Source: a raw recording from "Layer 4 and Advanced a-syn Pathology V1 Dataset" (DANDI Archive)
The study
Alpha-synuclein preformed fibrils, which seed Lewy-like aggregates, were injected into mouse primary visual cortex (V1), and neuronal calcium was imaged there in vivo: layer 4 in Scnn1a-Cre:GCaMP8s mice at 3-6 months, and Thy1-jRGECO1a mice at a later stage. The files do not say which mice got fibrils or were controls.

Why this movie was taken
It is one of many runs collected to follow V1 activity, not chosen for what it shows. Live mouse 1004, 3 months after injection, in a run labelled DG (read as drifting gratings); stimulus times are not stored. Two-photon imaging of GCaMP8s, targeted mainly to layer 4 excitatory neurons; it brightens when they fire and does not label aggregates. Left: fluorescence, fixed contrast. Right: same field, rise above each pixel's 30th percentile in this clip (dF/F), black 0% to white +67%; fine speckle is noise, embossed edges are tissue motion. Excerpt of raw frames 584-1183 of 1500, recorded at 10 Hz, 4 averaged per frame: 150 frames, 0 to 59.6 s of clip time. Frames were rigidly aligned and smoothed; bleaching was not corrected. Scale not recorded; the view may be rotated or mirrored.

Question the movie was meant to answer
Which labelled cells change in calcium signal during the run, when, and are changes isolated or shared across the field?

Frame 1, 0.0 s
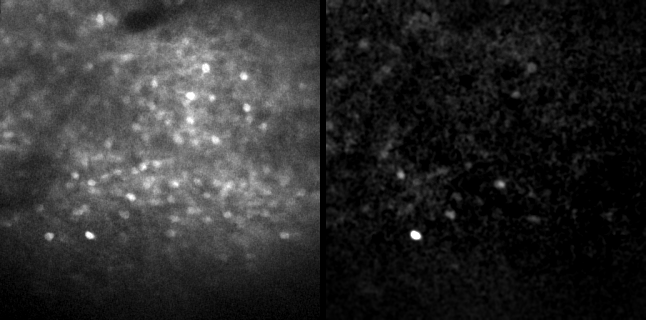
These are mainly layer 4 excitatory neurons of mouse visual cortex, which take thalamic input carrying visual signals and pass it on, chiefly to layer 2/3. Spikes open voltage-gated calcium channels, and the calcium that enters binds GCaMP8s and brightens it; the signal then fades as calcium is pumped out and unbinds. Labelled somata sit in a diffuse glow of dendrites and axons, and the dark gap at the top edge is probably a blood vessel. If gratings were shown, cells tuned to different orientations should fire at different times, whereas arousal or strongly shared input would move many together. Fibril-seeded alpha-synuclein could disturb this by altering synapses or excitability, but this mouse's treatment is unknown and aggregates are unlabelled.

The clip opens mid-run with sparse activity. One soma at the lower left is far above its own baseline, so it has probably just fired a burst; a second, below the centre, is moderately raised, and a few others only faintly. Many of the brightest somata in the upper cluster show little or no dF/F, so their brightness reflects steady indicator level or resting calcium rather than a current response. The neuropil is mostly near baseline, slightly higher on the left, which argues against a field-wide event now.

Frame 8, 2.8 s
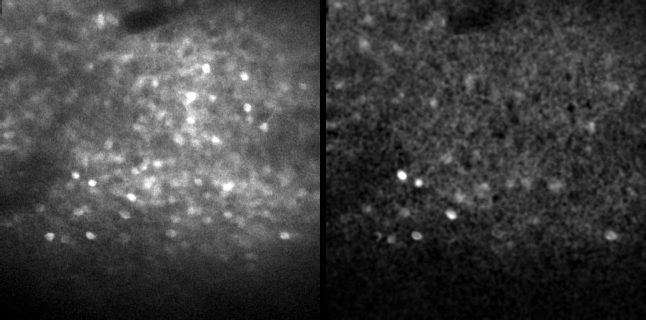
Activity passes from the first soma to other layer 4 cells, while a weaker rise spreads through the tissue. The lower-left soma fades over the interval, with a brief rebound at 1.6 s, as expected when firing slows and calcium is cleared; the cell below the centre is back near baseline by 0.8 s. At that moment another soma, to the right of it and lower, flares almost alone, so cells can fire before the shared rise. Two neighbouring somata on the left, little raised at 0.8 s, are both strongly active by 1.6 s. One stays high while the other declines from 2.0 s, so they probably share input but differ in firing. Another soma to their lower right and one at the far lower right join by 2.4 to 2.8 s.

From 1.6 s the neuropil climbs across most of the field, to about 16% above baseline by 2.8 s. This is probably summed calcium in many dendrites and axons, driven by a stimulus or arousal. Light in the vessel rises by a similar fraction, so blurred signal from above and below the plane contributes. Slight tissue motion at 2.8 s leaves the faintest somatic changes uncertain.

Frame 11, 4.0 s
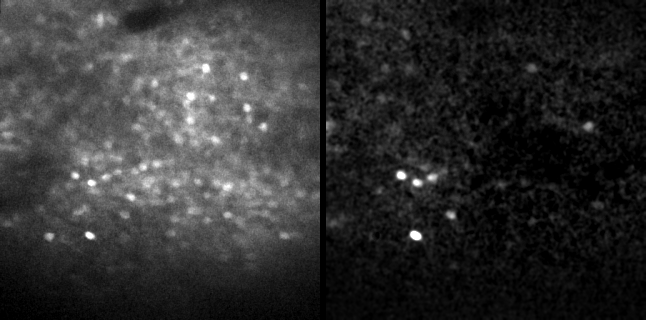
The shared signal peaks and then collapses while a small set of layer 4 cells stays active. Neuropil calcium reaches about 18% above baseline at 3.2 s, strongest in the upper field, then drops to a third of that by 4.0 s, lowest on the right and lingering on the left. That is fast enough for GCaMP8s decay after widespread input stops, though streaky edges at 3.6 s mean tissue motion may exaggerate the drop.

The lower-left soma climbs again by 3.2 s and stays high, so it has probably fired a second burst. The left pair remains strong, and a third soma beside it emerges at 3.2 s and strengthens by 3.6 s. This local co-activity suggests shared input or similar tuning. A cell on the right flares at 3.2 s then decays, the soma to the pair's lower right declines by 4.0 s, and the far lower-right one fades away. Since these time courses diverge from the neuropil's, somatic firing is not simply following the field-wide wave.

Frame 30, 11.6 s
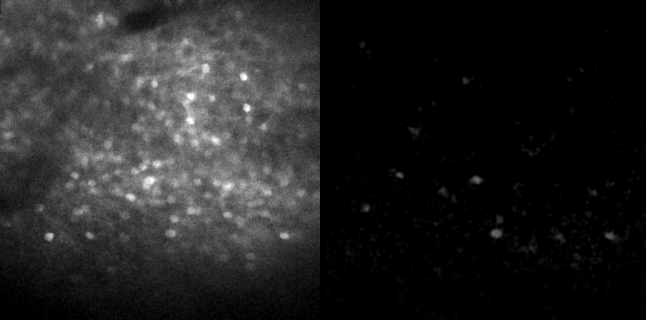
The first ensemble falls silent in steps while the shared signal returns several times with other layer 4 cells. The lower-left soma is still strong at 5.2 s but much weaker by 6.4 s. A soma right of centre flares at 6.0 s with a small neuropil rise, and at 6.8 s a brief rise covers most of the field and lights the far lower-right soma. It is gone 0.4 s later. One of the left pair fades; its partner persists, almost alone, at 8.0 s, when the tissue is about 12% below baseline. That outlasts a single GCaMP8s transient, so this cell probably kept firing.

A larger rise begins on the right at 8.4 s and covers most of the field by 9.2 s, with the right-of-centre soma active again and another below centre. Several bright upper somata stay near baseline and stand out as dark holes, supporting the view that their brightness is not current firing. The neuropil fades by 10.0 s, jumps once more at 10.8 s with a soma near the centre, and is silent again by 11.2 s.

Changing membership under recurring, often sub-second waves could reflect different gratings, or repeated arousal; without stimulus times neither can be confirmed.

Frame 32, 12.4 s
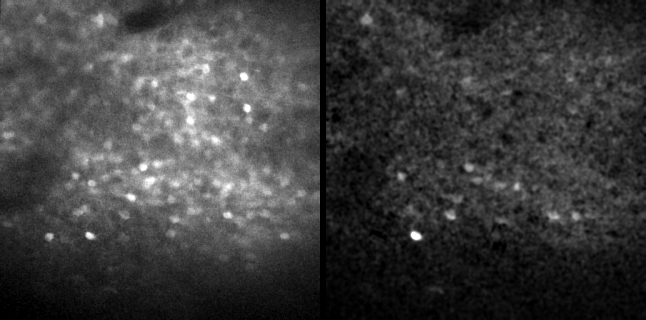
A new shared rise sweeps the field, and a different set of layer 4 cells fires with it. At 12.0 s neuropil calcium is still slightly below baseline overall, yet by 12.4 s it is up by about 15% across most of the tissue. A jump within one 0.4 s step, with no visible displacement, suggests near-synchronous input to many cells. The light in the vessel rises by a similar fraction, so the vessel cannot exclude a general brightening, and blurred light from other depths adds to the signal; the unequal responses of individual somata are the better evidence for neural activity.

A lower-left soma, faintly raised at 12.0 s, becomes by far the strongest responder, probably with a burst. Cells near the centre and at the lower right rise more modestly. Meanwhile the soma below the centre and the far lower-right one fade toward baseline as the neuropil climbs, so they are not carried along with it.

This rise follows the brief one at 10.8 s by only 1.6 s, whereas earlier gaps were longer, which fits irregular arousal or network events at least as well as evenly timed gratings.

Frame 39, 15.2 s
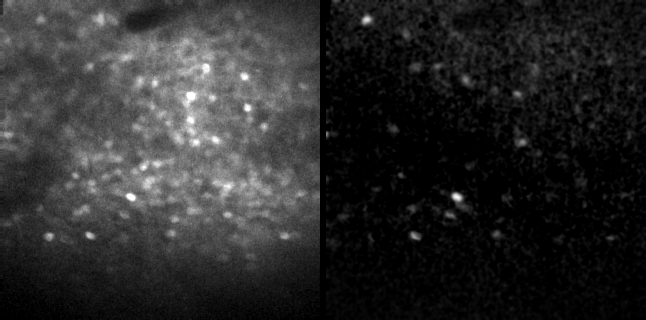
The shared rise proves to have two steps, and recruitment passes through several layer 4 cells before the population quiets. Neuropil calcium holds moderate through 13.2 s, then jumps at 13.6 s to about 23% above baseline, probably from a second volley of widespread input arriving before the first had cleared. Two upper-left somata and a close pair below the centre brighten by 13.2 s, ahead of that jump. A soma left of the pair then flares at 13.6 s, with raised signal around it that may come from its dendrites or from active neighbours.

By 15.2 s the neuropil is near baseline except faintly in the upper field, which again clears last. The pair has faded, but the late-flaring soma, the topmost left one and the lower-left one persist while declining, as expected if strong bursts leave more calcium to clear or firing continues. A weak response right of centre appears at 14.8 s, during the neuropil's fall, so recruitment is staggered. Slight motion at 14.0 to 14.8 s makes the faintest changes uncertain.

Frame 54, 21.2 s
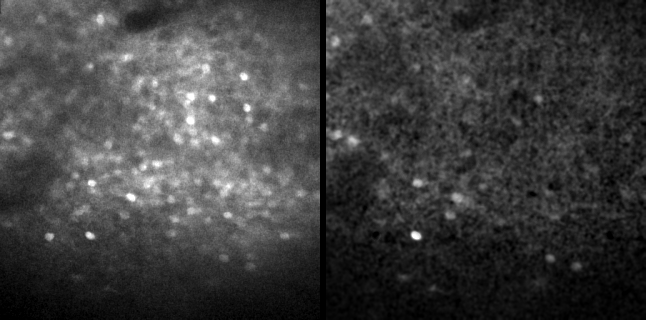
Layer 4 passes through partial waves and an almost silent spell into a new field-wide rise. From 15.6 s neuropil calcium is weakly raised, mainly in the upper and left field, while the lower-left soma flares, probably with a fresh burst on top of its declining signal, and the late-flaring soma keeps fading. Left-edge cells join at 16.8 s. At 17.6 s a short shared rise of about 10% accompanies a string of left-side cells plus one upper cell, which stay active at 18.4 s after the neuropil has fallen and the lower-left soma has weakened. This is a local ensemble, perhaps sharing input or tuning. Streaks at 17.2 s make its start hard to time.

These cells decay together, and by 19.6 s the tissue is about 13% below baseline, so widespread drive has probably lapsed. Two lower-right somata brighten at 20.0 to 20.4 s, with faint neuropil first on that side, before the field-wide rise of 21.2 s. The lower-left soma is then the strongest, and several of the left cells and the late-flaring soma are active. The same cells can therefore join successive waves, so membership is only partly reshuffled.

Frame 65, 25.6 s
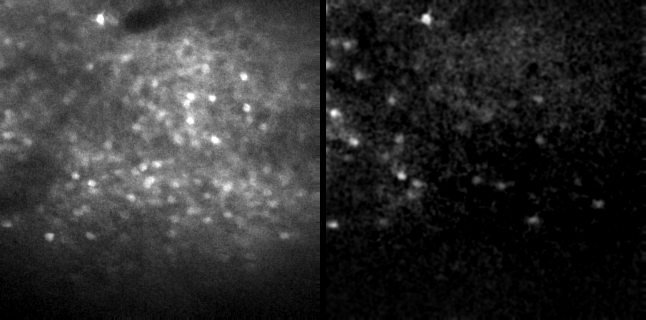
The shared signal persists unevenly, with activity increasingly concentrated in layer 4 cells on the left. Neuropil calcium dips at 21.6 s but is high again through 22.8 s, so input probably continued, then roughly halves at 23.2 s, most on the right, and falls in the lower field by 24.0 s. The upper field does not clear; it stays raised and is strong again at 25.2 s, perhaps because input or calcium clearance differs there. The lower-left soma fades from its burst. The field slides sideways at 23.2 s and stays displaced, and paired dark holes and crescent edges around somata at 22.0 to 23.2 s show motion, so the faintest central changes are unreliable. Somata that stay bright for over a second, such as one below left of centre and one on the right, more probably fired.

From 24.0 s, a left-side soma with raised signal around it and cells nearer the left edge stay active, suggesting local shared input. That soma weakens by 25.6 s, as does an upper-right one. A far lower-left cell flares at 24.8 s and the soma beside the vessel at 25.6 s as the neuropil finally falls, so individual cells burst at their own times.

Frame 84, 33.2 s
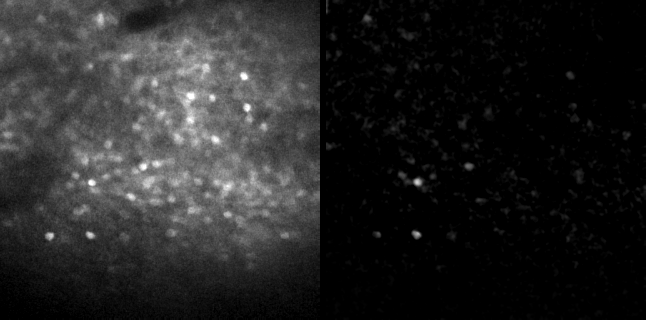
Layer 4 goes through two further shared rises, handing activity to new cells, then becomes nearly silent. One bright upper-cluster soma flares at 26.4 s, probably in a burst, ahead of a brief neuropil rise at 26.8 s; a faint line above it may be its dendrite. Steady brightness therefore did not mean this cell was unresponsive. At 27.2 s the neuropil is back at baseline while this soma is at its strongest. By 28.0 s it has dimmed, a neighbour has risen and a second, longer shared rise is under way, while the vessel-side soma and left-edge cells have faded.

Neuropil stays raised through 30.4 s, then falls first on the left and below, clearing late in the upper field. A lower-left soma remains strong from 28.0 to 32.0 s, longer than a single GCaMP8s transient, so it probably kept firing; its left neighbour is strongest at 30.8 s. A soma left of centre also outlasts the wave.

A weak rise at 32.4 to 32.8 s brings a left-side soma to its peak, and this cell is already decaying at 33.2 s, when widespread drive has probably lapsed. Crescent edges at 29.6 s, the strongest motion of this interval, make faint changes uncertain.

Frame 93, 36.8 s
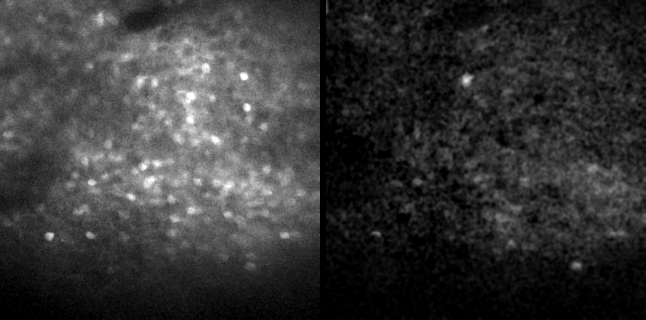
Layer 4 makes a brief, partial rise, falls almost silent, then starts a broader wave weighted toward the right. At 33.6 s the left-side and lower-left somata still outlast the previous wave, but by 34.4 s they have faded as neuropil calcium rises weakly, mainly in the middle and lower right. By 34.8 s a soma near the lower-right edge flares and two neighbours near the centre brighten modestly. The neuropil is gone by 35.2 s, so the shared input was probably short, but these three somata remain visible over silent tissue and fade by 36.0 s. They were recruited with the shared drive and outlasted it, rather than firing on their own. At 35.6 s nearly all tissue is below baseline.

Neuropil returns faintly in the lower field at 36.0 s and covers most of the field by 36.8 s, strongest at the lower right and weak at the lower left. A soma below the lower-right one is active from the start, and an upper-cluster soma then flares, probably in a burst. Shared input therefore seems to reach parts of the field unequally, perhaps through local differences in tuning or retinotopy.

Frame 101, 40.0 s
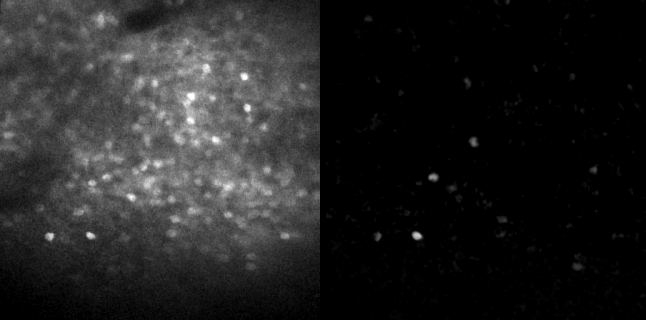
The wave that began at the lower right spreads through most of layer 4, then collapses, leaving a few cells firing as it ends. By 38.0 s neuropil calcium is raised on the left as well, and a left-side soma, one below the centre and one at the upper right brighten with it. The upper-cluster soma that flared at 36.8 s is already decaying, so its burst was probably brief and early in the wave. The left-side soma weakens by 38.4 s and is near baseline by 38.8 s, while neuropil stays highest in the upper right, so shared input lapses, or calcium clears, at different times across the field.

By 39.6 s neuropil is low almost everywhere, yet a lower-left soma and one near the centre, both near baseline at 38.8 s, are strongly active, probably from late bursts. They dim by 40.0 s as a soma left of centre strengthens in near-silent tissue. This again suggests that individual bursting can outlast or follow the widespread drive.

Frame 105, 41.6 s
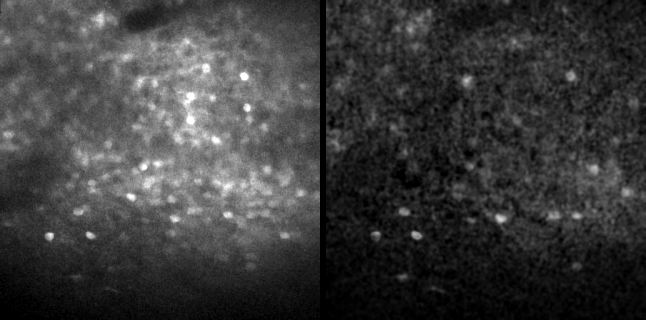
Layer 4 passes from near silence into another shared wave, which again starts at the lower right and recruits the upper field last. By 40.8 s the left-of-centre soma has faded, as expected once its firing stops, and neuropil calcium is only faintly raised, mainly at the lower right. By 41.2 s it has climbed through the middle and right, and by 41.6 s across most of the field, though weakly left of centre. This repeats the lower-right starts seen near 20.4 and 36 s and makes a spatial bias in shared input more likely, perhaps from retinotopy or tuning.

The lower-left soma, almost recovered by 40.8 s, flares at 41.2 s, probably with a fresh burst. Right-side somata, one below centre and a lower-right pair strengthen with it; two upper somata join only at 41.6 s. A thin process and a small spot near the bottom brighten with the wave. The tissue is not displaced as the rise builds, so the spread from lower right to upper field is probably calcium rather than motion.

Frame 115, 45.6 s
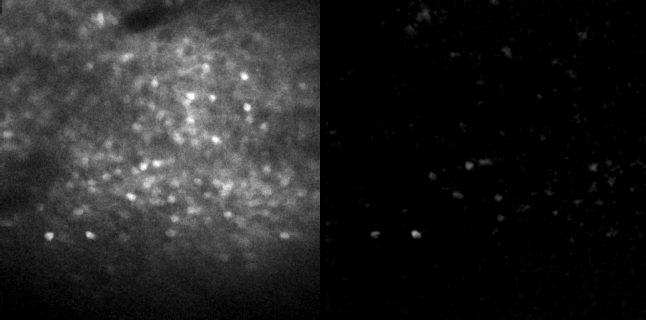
Layer 4 holds the shared wave for about three more seconds while its firing cells change, then falls almost silent. Neuropil calcium peaks at 42.0 s and stays moderately raised through 44.4 s, longer than a single brief volley would be expected to last, so widespread input probably continued. Most somata active at 41.6 s have nonetheless dimmed by 42.4 s, when a lower-right soma is the clearest responder.

The two lower-left neighbours then fire with staggered onsets. The outer one flares at 42.8 s and is still strong at 44.0 s; the inner one begins to rise at 43.2 s, is strong by 43.6 s and brightest at 44.4 s. They overlap for about a second, so they probably share drive but differ in onset and duration. A soma near the centre also persists from 43.6 s.

Neuropil falls first in the lower field and lingers in the upper right, before dropping to or below baseline nearly everywhere by 45.6 s. The lower-left pair and a few central cells are still decaying then. The field is slightly displaced from 43.6 s and streaks at 44.8 s indicate motion, making faint changes uncertain.

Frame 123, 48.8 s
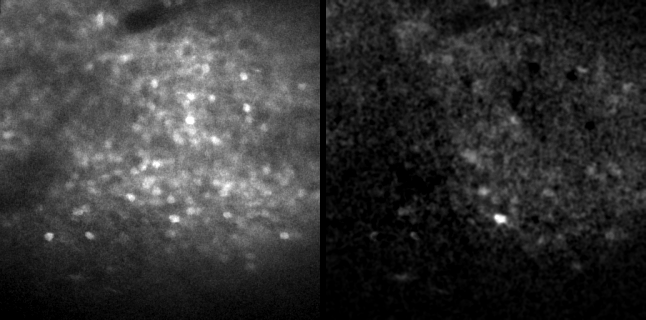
Layer 4 makes a short, weak shared rise, falls almost silent around one active cell, then starts another wave. By 46.0 s the lower-left pair has nearly recovered, and very faint neuropil calcium returns in the middle and lower right. At 46.8 s a rise of about 9% covers most of the field and a soma below the centre flares, with smaller responses in several lower cells. The neuropil is below baseline by 47.2 s, but that soma stays strong through 47.6 s and is fading by 48.4 s, so it probably fired a burst that outlasted the shared drive. The field slips back by a small step at 47.2 s, which may sharpen the fall.

At 48.8 s neuropil jumps by about 21 percentage points in one 0.4 s step, the steepest shared rise of the clip, weakest on the left, and a different soma farther below flares, probably with its own burst. The tissue is not displaced at this onset. Several bright upper somata stay near their own baseline and therefore look like dark holes in the rising neuropil; they did not join this wave. Near-synchronous input to many cells is the simplest reading.

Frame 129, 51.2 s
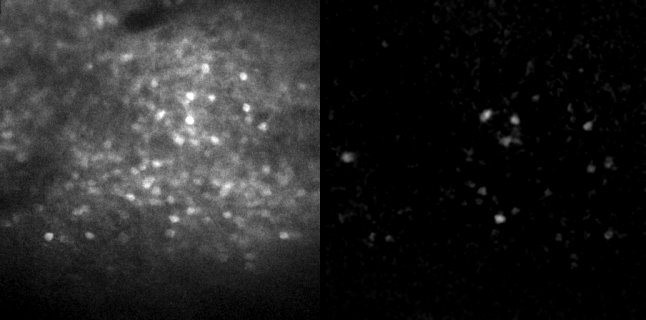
Layer 4 adds bursts to the shared rise, then starts a second one that recruits other cells before widespread activity collapses. Neuropil calcium strengthens by 49.2 s, mainly in the middle and right, as a bright upper-cluster soma and a right-side soma join the one below centre. Neuropil falls by 50.0 s, but all three stay strong and then decay gradually, the lower one outlasting any single brief transient, so it probably kept firing.

Neuropil climbs again by 50.8 s to about the same height, most in the upper right, and two neighbours of the upper-cluster soma and a right-side cell brighten. At 51.2 s they and a left-edge soma stand out over tissue that has dropped below baseline in one 0.4 s step. Measured from the level of the quiet tissue, about two-thirds of the signal is lost, a half-time near 0.25 s. That is close to the 0.2 s half-decay reported for jGCaMP8s in fly visual neurons [PMC10060165], so sudden loss of drive could suffice. A small displacement at 50.4 to 50.8 s also ends then and may sharpen the drop. The somatic bursts outlasted it, so they are probably genuine.

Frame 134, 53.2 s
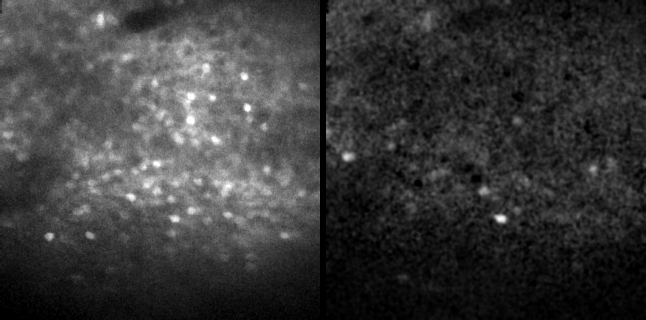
Layer 4 stays almost silent for about a second, then enters another shared rise in which two cells probably burst again. Through 52.0 s nearly all tissue remains at or below baseline, while the upper-cluster neighbours decay gradually, as expected when bursts end and calcium is cleared. The left-edge soma and one below the centre dim too, but both brighten again from 52.4 s and are the strongest responders at 53.2 s, so renewed drive probably reaches cells that had not fully recovered.

Neuropil calcium returns faintly at 52.4 s and climbs over the next 0.8 s across the upper and middle field, including the left, with little change near the bottom. A right-side soma also responds. Because this rise does not begin at the lower right, that starting site is not fixed, which weakens a purely retinotopic explanation. The frame shifts and dark holes return as it builds, so a focus change may inflate it.

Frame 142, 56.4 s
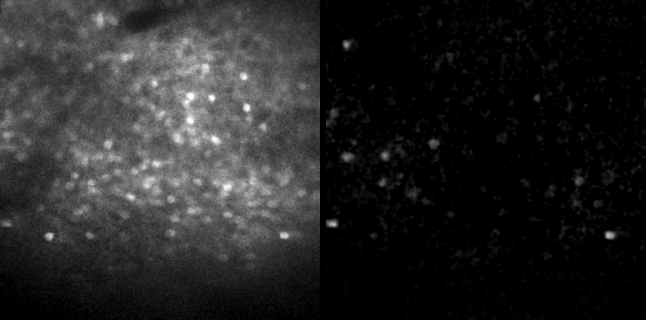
Layer 4 sustains the shared wave for about two more seconds while firing passes between cells, then widespread activity collapses, leaving a mostly left-side ensemble. Neuropil calcium covers most of the field by 53.6 s. The soma below the centre fades by 54.4 s as its left neighbour rises, staying strong through 55.2 s. A lower-right soma, faint at 54.4 s, flares by 54.8 s, peaks near 55.2 s and then decays, as expected after a burst.

By 56.0 s neuropil has dropped in the middle and lower right but lingers on the left and in the upper field, where several left-side somata and one at the upper left are active. Late input on the left probably prolongs activity there, so the upper field is not always alone in clearing last.

At 56.4 s nearly all tissue is at or below baseline. The earlier crescent edges and dark holes have gone, so refocusing may exaggerate this drop, but the surviving somatic signals are probably genuine.

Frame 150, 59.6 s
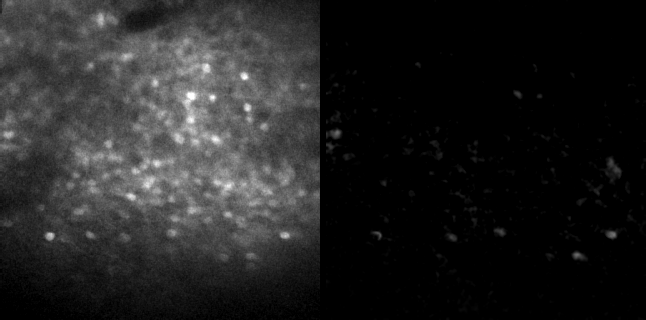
Layer 4 makes two brief shared rises, then ends the clip nearly silent with scattered cells active. The left-side ensemble is decaying by 56.8 s, as expected when bursts end. At 57.2 s neuropil calcium jumps across most of the field; by 57.6 s it has withdrawn from the right and lower field but remains on the left, where two left-edge somata flare, probably in bursts. The neuropil falls below baseline by 58.0 s, yet the pair fades gradually, and one member is still raised at 59.6 s. A small displacement at 57.2 s may exaggerate that onset.

Drive returns faintly in the middle and lower field at 58.4 s and peaks at 58.8 s as a rise of about 7%, strongest on the right, with a right-side group and an upper-cluster soma. It is gone by 59.2 s, when those cells are already weakening. A lower-right soma stays raised throughout, so it probably kept firing. Lower somata seen at 59.6 s may reflect motion, given a crescent edge there.

Over the minute, irregular shared waves recruit changing subsets while some cells outlast them or fire alone. Arousal or network input could explain this; neither grating tuning nor a fibril effect can be judged.

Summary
Labelled, mainly layer 4 neurons take in visual and local network input; spiking lets calcium enter and brightens GCaMP8s, which dims as calcium is cleared. Over the minute, this population alternated between widespread rises in neuropil calcium, probably the summed activity of dendrites and axons, and near silence. The field mean ranged from about 13% below to 23% above baseline, highest at 13.6 s. Rises began at about 1.6, 6.8, 8.4, 10.8, 12.4, 20.8, 26.8, 28.0, 36.8, 41.2, 46.8, 48.8, 52.8, 57.2 and 58.8 s, some lasting under a second and others several. Many grew or fell within one 0.4 s step, and quiet was deepest near 8, 19.6, 35.4, 48 and 52 s. Within each, a small, changing set of somata responded more strongly, probably with bursts. A lower-left soma fired repeatedly up to about 46 s and then stayed mostly quiet, while upper-cluster cells were prominent at 26.4 to 27.2 and 36.8 s, a soma below the centre from 48.8 s and a lower-right one from 54.8 s. Some bursts outlasted the shared signal or preceded it. At 59.6 s the tissue was nearly silent, with a few somata still raised.

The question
The movie answers this partly. Changes are both shared and isolated: neuropil rises across much of the field at 12.4, 36.8 and 48.8 s, whereas single cells or small groups stand out in quiet tissue at 0.8, 8.0, 27.2, 39.6 and 47.6 s. The strongest somatic changes are clear and can be timed to roughly one frame, and the responding cells differ between waves. Faint changes are not reliable: motion affects 22 to 31 s most, and neuropil contaminates somatic signals. Light over the vessel rises by a similar fraction to the tissue, so the shared signal includes blurred light and a general brightness change cannot be fully excluded, although bright silent somata rise less than their surroundings. The waves have no regular period, and this mouse's spontaneous run shows field-wide swings at least as large, so gratings are not needed to explain them. In other work, neuropil fluctuations in V1 are coherent over at least 200 µm independently of the stimulus [PMC5519560]. Without stimulus times or treatment identity, neither grating responses nor a fibril effect can be judged.

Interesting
1. Tissue motion and the shared signal are related but separable. Frames in which the field is displaced have a higher shared signal (on average about 8% against 3% above baseline), yet most steep rises, including those at 12.4, 36.8, 41.6 and 48.8 s, start in undisplaced tissue. I am fairly sure of both. Movement-linked arousal is a good candidate, since movement could follow or accompany network drive; focus shifts alone are unlikely to explain the onsets. Recording running and pupil size, with a calcium-insensitive reference fluorophore, would test this.

2. The two lower-left neighbours burst with staggered, overlapping time courses: the outer one leads by under a second at 42.8 s, but the inner one is first at 28.0 s. They may share input yet differ in tuning or excitability. The bursts are fairly certain; there is no fixed order. Neuropil-corrected traces across all runs, aligned to grating direction, would test this.

3. Shared rises often begin on the right or lower right (8.4, 20.4, 36, 41.2 and 58.8 s), and calcium often clears late in the upper field (15.2, 25.2, 30.8 and 44.8 s). This could reflect retinotopy, uneven input or depth differences. Confidence is moderate for the bias and low for its cause, since the rise at 52.8 s began in the upper and middle field. Retinotopic mapping and multi-plane imaging would help.

